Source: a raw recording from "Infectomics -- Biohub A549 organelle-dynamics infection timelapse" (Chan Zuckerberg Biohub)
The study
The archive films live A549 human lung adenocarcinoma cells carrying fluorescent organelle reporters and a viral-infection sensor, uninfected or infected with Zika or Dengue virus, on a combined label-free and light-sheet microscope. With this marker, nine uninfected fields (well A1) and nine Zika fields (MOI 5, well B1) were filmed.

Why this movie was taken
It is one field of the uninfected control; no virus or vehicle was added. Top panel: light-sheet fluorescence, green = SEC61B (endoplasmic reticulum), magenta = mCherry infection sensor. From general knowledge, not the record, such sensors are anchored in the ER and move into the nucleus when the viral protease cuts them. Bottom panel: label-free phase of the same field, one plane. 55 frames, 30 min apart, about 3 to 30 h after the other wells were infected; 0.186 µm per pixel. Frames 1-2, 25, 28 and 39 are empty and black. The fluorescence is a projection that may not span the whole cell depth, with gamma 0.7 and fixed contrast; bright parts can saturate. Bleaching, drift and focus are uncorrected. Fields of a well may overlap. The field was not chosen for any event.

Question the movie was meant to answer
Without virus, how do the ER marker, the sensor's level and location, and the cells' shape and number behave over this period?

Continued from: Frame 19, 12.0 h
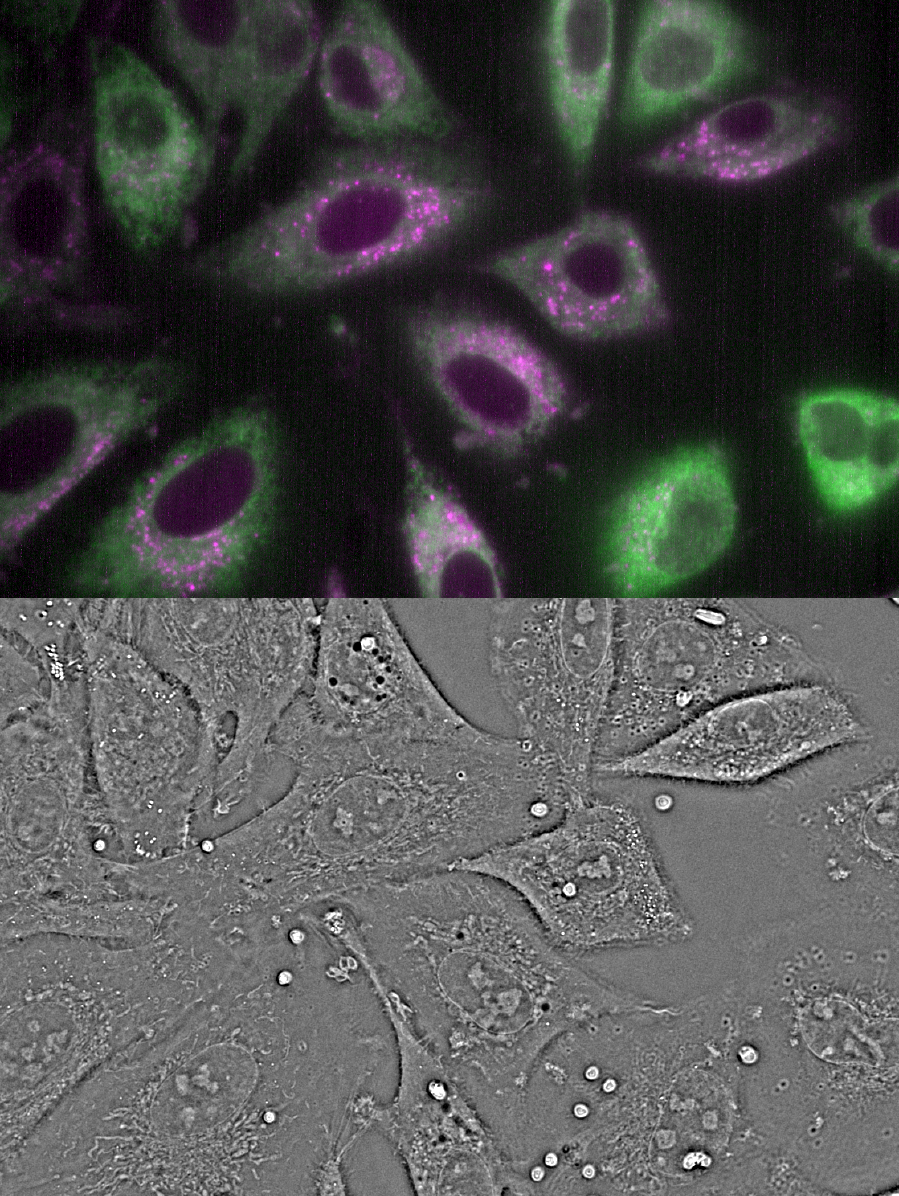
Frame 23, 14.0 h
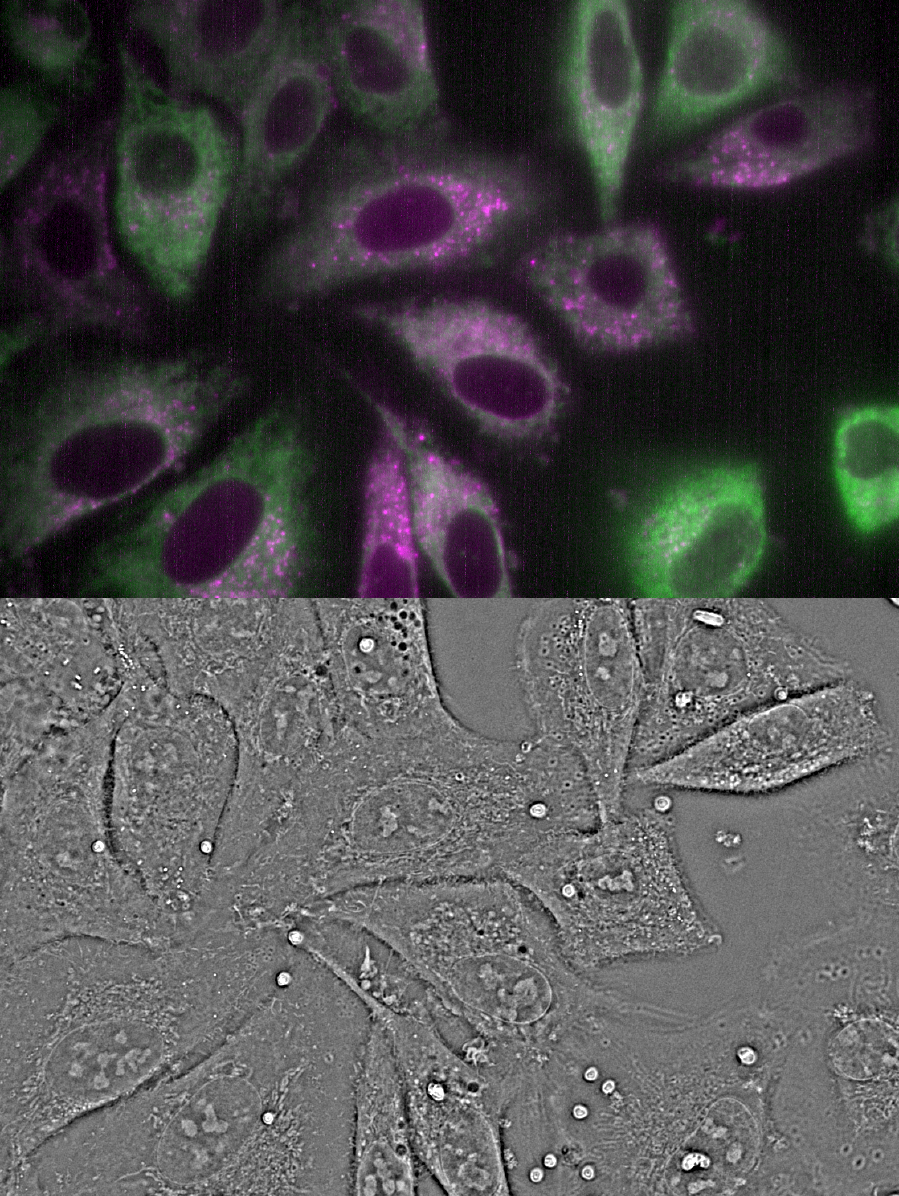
The cells now mainly close gaps by advancing along one another, with no division or death. The mCherry-rich narrow cell re-enters from 12.5 h and brings its nucleus into view by 13.5-14.0 h, pressed alongside its neighbour, so its earlier withdrawal was a pause rather than lost motility. Its nucleus has a stronger mCherry tint than others but stays dimmer than its punctate cytoplasm, which fits higher sensor expression or out-of-focus light better than release.

At upper left, a slender cell moves its nucleus down and fills the gap beside the oval cell. The oval cell's nucleus is now clear and it has not divided, favouring simple contraction over my suggestion of pre-mitotic rounding.

The central cell gathers SEC61B and puncta into a pointed extension opposite its nucleus, probably repolarising. The polygonal cell again loses its left tip, while the upper narrow cell's SEC61B-filled tail reaches it.

The common shift of the nuclei is field drift; beyond it, the large left-hand cell's nucleus still gains a few micrometres on its neighbours, supporting active migration.

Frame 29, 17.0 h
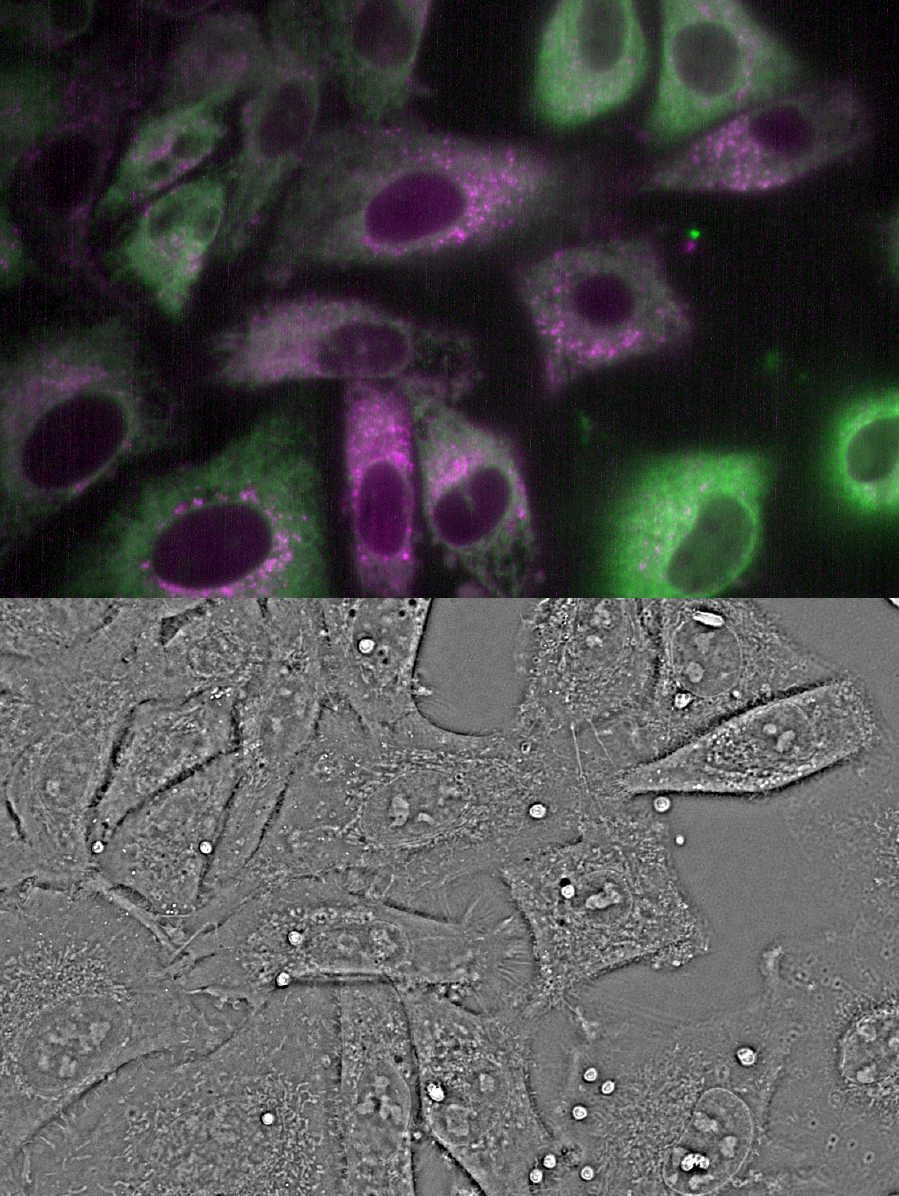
The oval cell at upper left has divided. Its nucleus was still visible and the cell still spread at 14.5 h, so mitotic rounding took an hour or less, and its shortening hours earlier was a separate contraction. By 15.5 h it is a sphere with SEC61B around a dark interior, consistent with ER excluded from the spindle and chromosomes. Two daughters are apart by 16.0 h, and by 17.0 h they have flattened side by side with SEC61B-outlined nuclei. A rounded cell cut off at the upper edge may also be dividing.

The central cell completes its repolarisation: its SEC61B-rich end leads, and its nucleus follows by more than 20 µm in three hours, over its own length and far beyond any field drift. Fibres trailing toward the polygonal cell are probably retraction fibres. The narrow mCherry-rich cell advances until its blunt front abuts it, while its neighbour loses its anchored process and its nucleus becomes cleft, perhaps an envelope fold under compression.

The upper narrow cell withdraws its tail and broadens after 16.0 h, probably as adhesion fails.

Sensor mCherry stays punctate; the daughters' nuclei are no brighter than their cytoplasm, so division has not mimicked release.

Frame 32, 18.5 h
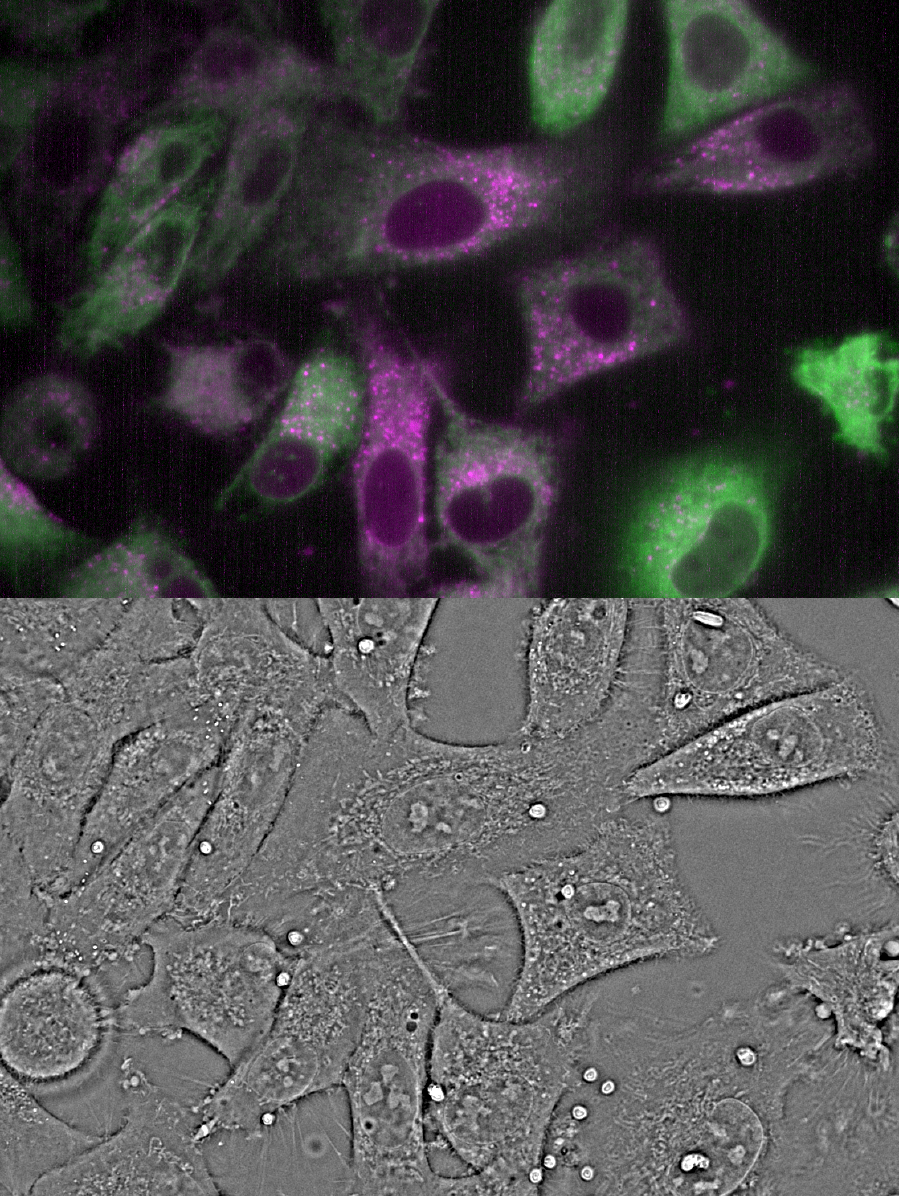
The control layer is proliferating in a cluster. The large lower-left cell most likely divides: its SEC61B-outlined nucleus is intact at 17.0 h, though phase shows no nucleoli, so it may already be in prophase. By 17.5 h the cell has contracted and lost that outline, and at 18.0 h two smaller cells with similar SEC61B and puncta lie apart. The upper one's lobed nucleus becomes smooth by 18.5 h, as expected of envelope re-formation; the furrow itself was not caught. The flat cell at the left edge retracts and becomes a sphere ringed by retraction fibres, with no visible nucleus, probably in mitosis.

The bright right-edge cell rounds by 18.0 h, then becomes ragged and crumpled; it could be dying or a daughter respreading.

The central cell detaches its rear from the polygonal cell and compacts, while the cleft-nucleus neighbour extends a thin process past it. That nucleus turns but keeps its cleft, supporting a true fold.

Sensor mCherry shows no convincing nuclear release.

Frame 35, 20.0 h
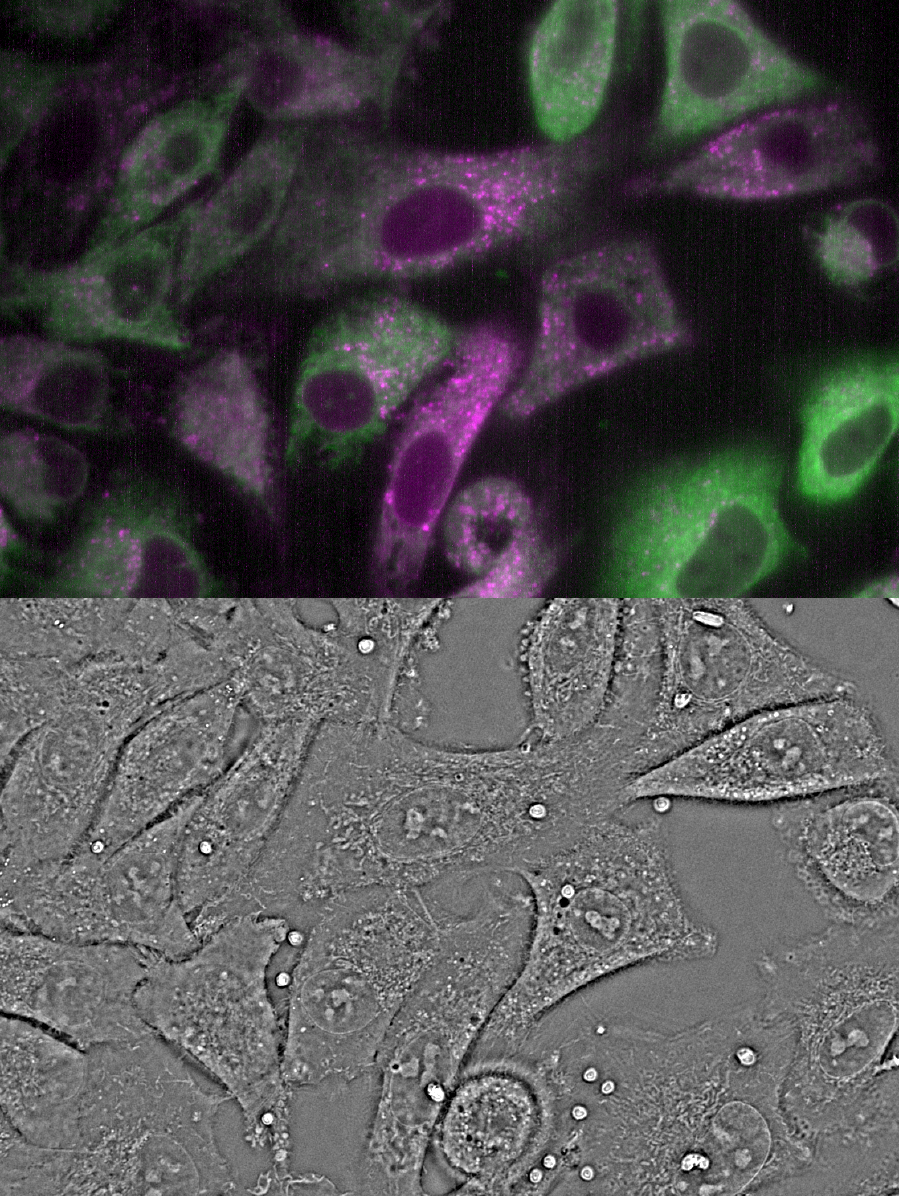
The control layer keeps proliferating. The sphere at the left edge was mitotic: two separate cells occupy its place at 19.0 h, and by 20.0 h both have spread and show SEC61B-outlined nuclei. The cleft-nucleus cell probably enters mitosis next: it withdraws its thin process, contracts by 19.5 h and is a sphere at 20.0 h, with SEC61B and puncta surrounding a dark interior. Puncta crowd into its cleft at 19.0 h, so a centrosome-associated indentation now competes with compression as the cause.

The bright right-edge cell respreads smoothly around an intact nucleus, so it was not dying; a recent division remains possible.

As the process withdraws, the narrow mCherry-rich cell thrusts its front into the fibre-lined gap and its left neighbour broadens, suggesting that freed space permits spreading. The upper-left daughters slide apart.

Sensor puncta persist without convincing nuclear release; the 19.5 h fluorescence is defocused, so its diffuse mCherry is not redistribution.

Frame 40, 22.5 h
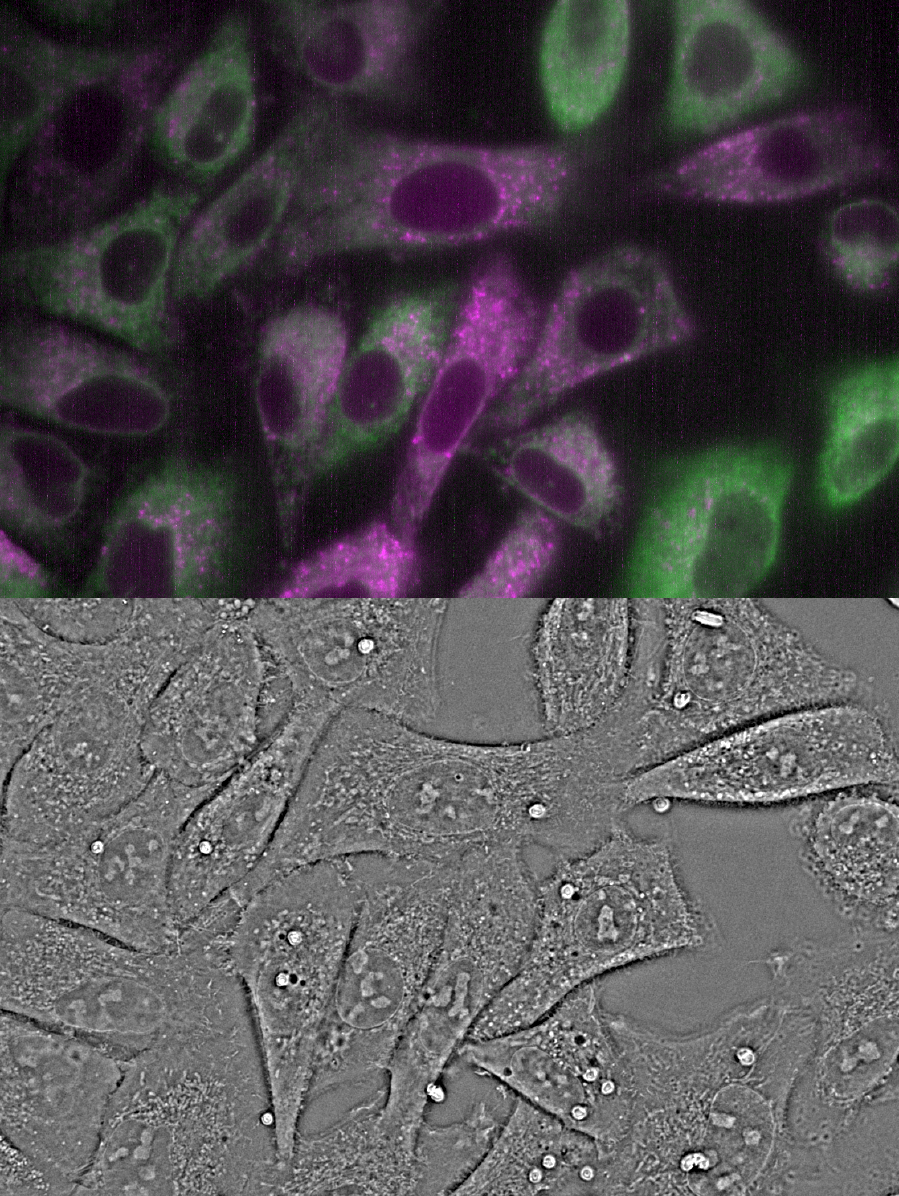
The cleft-nucleus cell completes the mitosis suspected at 20.0 h. By 20.5 h two small cells have replaced the sphere, each with SEC61B around a compact nucleus, so the furrow fell between frames and the ER quickly enclosed both chromatin masses. The upper daughter respreads by 21.0 h with an indented nucleus, which becomes larger and smoothly oval by 22.5 h, as expected of chromatin decondensation, nuclear import and envelope growth. The mother's cleft therefore did not persist in this daughter. Its sibling leaves view at the lower edge.

The triangular cell to the left migrates into the neighbouring gap while its nucleus moves down and trails a tapered tail. Its SEC61B-rich neighbour narrows, and with the mCherry-rich narrow cell they now lie parallel, probably aligned by contact and crowding.

In the broad cell above them, sensor puncta spread from one side to around the nucleus. Nuclear mCherry there and in the daughter remains modest, without convincing evidence of release.

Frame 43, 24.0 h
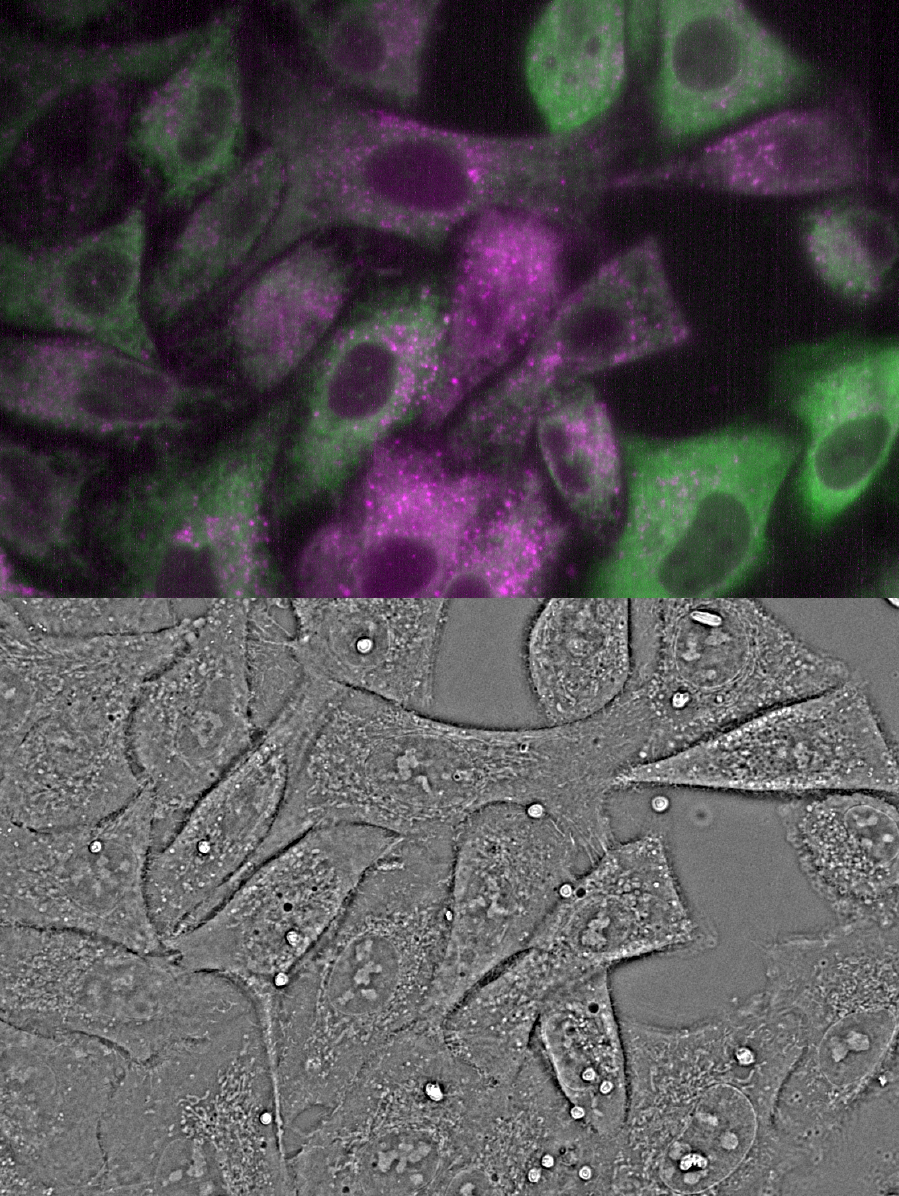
The cells exchange space by coordinated retraction and spreading, with no division or death. The mCherry-rich narrow cell still stretches toward the lower edge at 23.0 h, then withdraws its tail by 24.0 h and gathers into a broad wedge against the central upper cell, probably as rear adhesions fail and actomyosin pulls the body forward. From below, two mCherry-rich cells advance into the vacated gap and bring their nuclei into view, far beyond any field drift. The triangular cell likewise pulls its body up and away, drawing its rear into a long thin retraction strand still anchored at its tip. The parallel alignment I described at 22.5 h was therefore temporary.

Both contracted cells lose clear nuclear outlines. In the narrow cell, sensor puncta and diffuse cytoplasmic mCherry overlie the nuclear area, so a thicker cell body or a focal change explains this better than sensor release; early mitotic rounding remains possible. The small, probable daughter cell turns upright and narrows, and SEC61B again indents its nucleus, perhaps through crowding.

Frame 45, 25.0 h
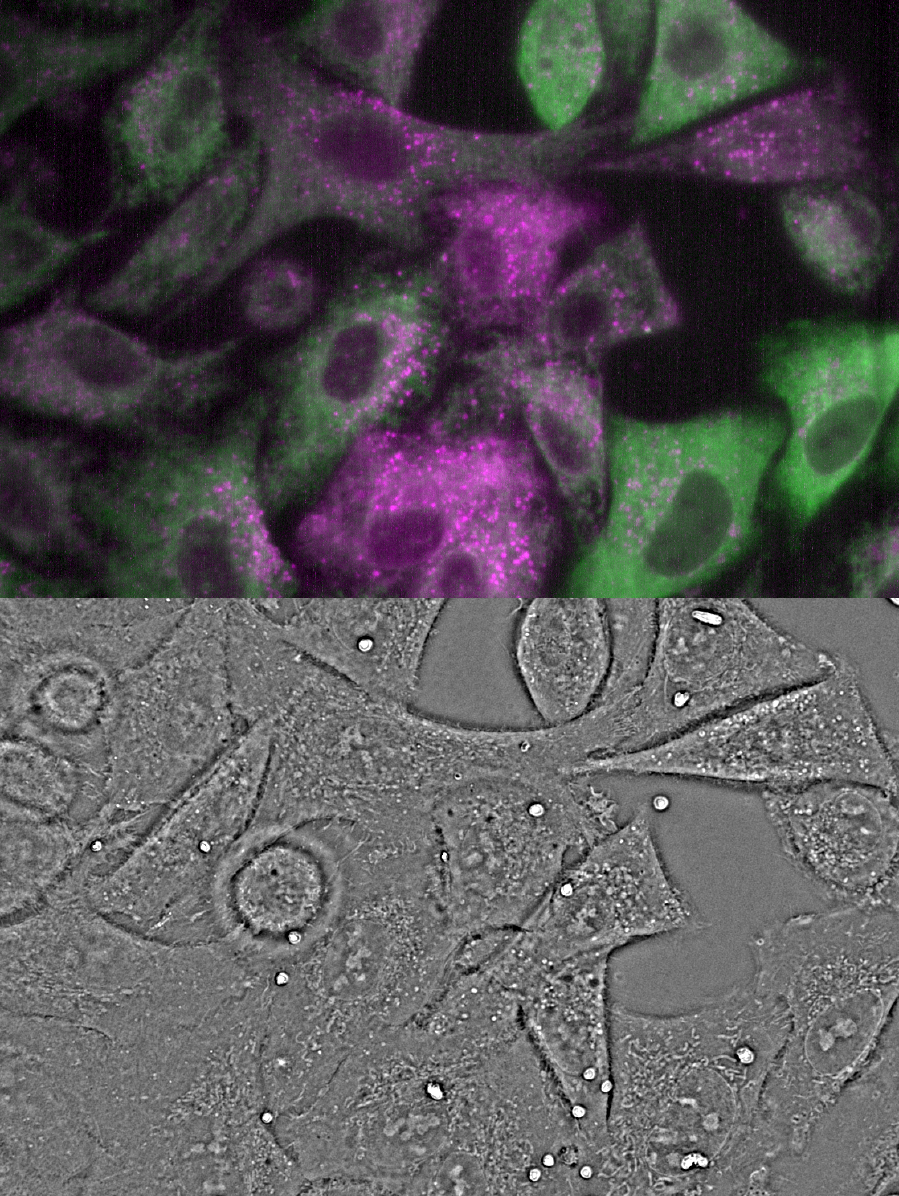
The triangular cell is very probably entering mitosis. By 24.5 h it has given up its anchored retraction strand and contracted into an oval, and by 25.0 h it is a sphere with fine retraction fibres. Cortical actomyosin tension and osmotic pressure typically drive this rounding. SEC61B and mCherry are now confined to a small, mostly peripheral ring with no clear nucleus, though chromosomes are unlabelled. The contraction at 24.0 h was therefore probably early rounding rather than only migration.

At the left edge, a cell with little reporter signal rounds by 24.5 h, and two rounded bodies occupy its place at 25.0 h, so it has probably divided. The SEC61B-bearing cell below them pulls its pointed corner back.

The mCherry-rich narrow cell instead respreads against the broad upper cell, and its nucleus reappears darker than its cytoplasm, arguing against both mitosis and sensor release. The small probable daughter elongates and its nuclear indentation smooths out, so that deformation was reversible or depended on focus.

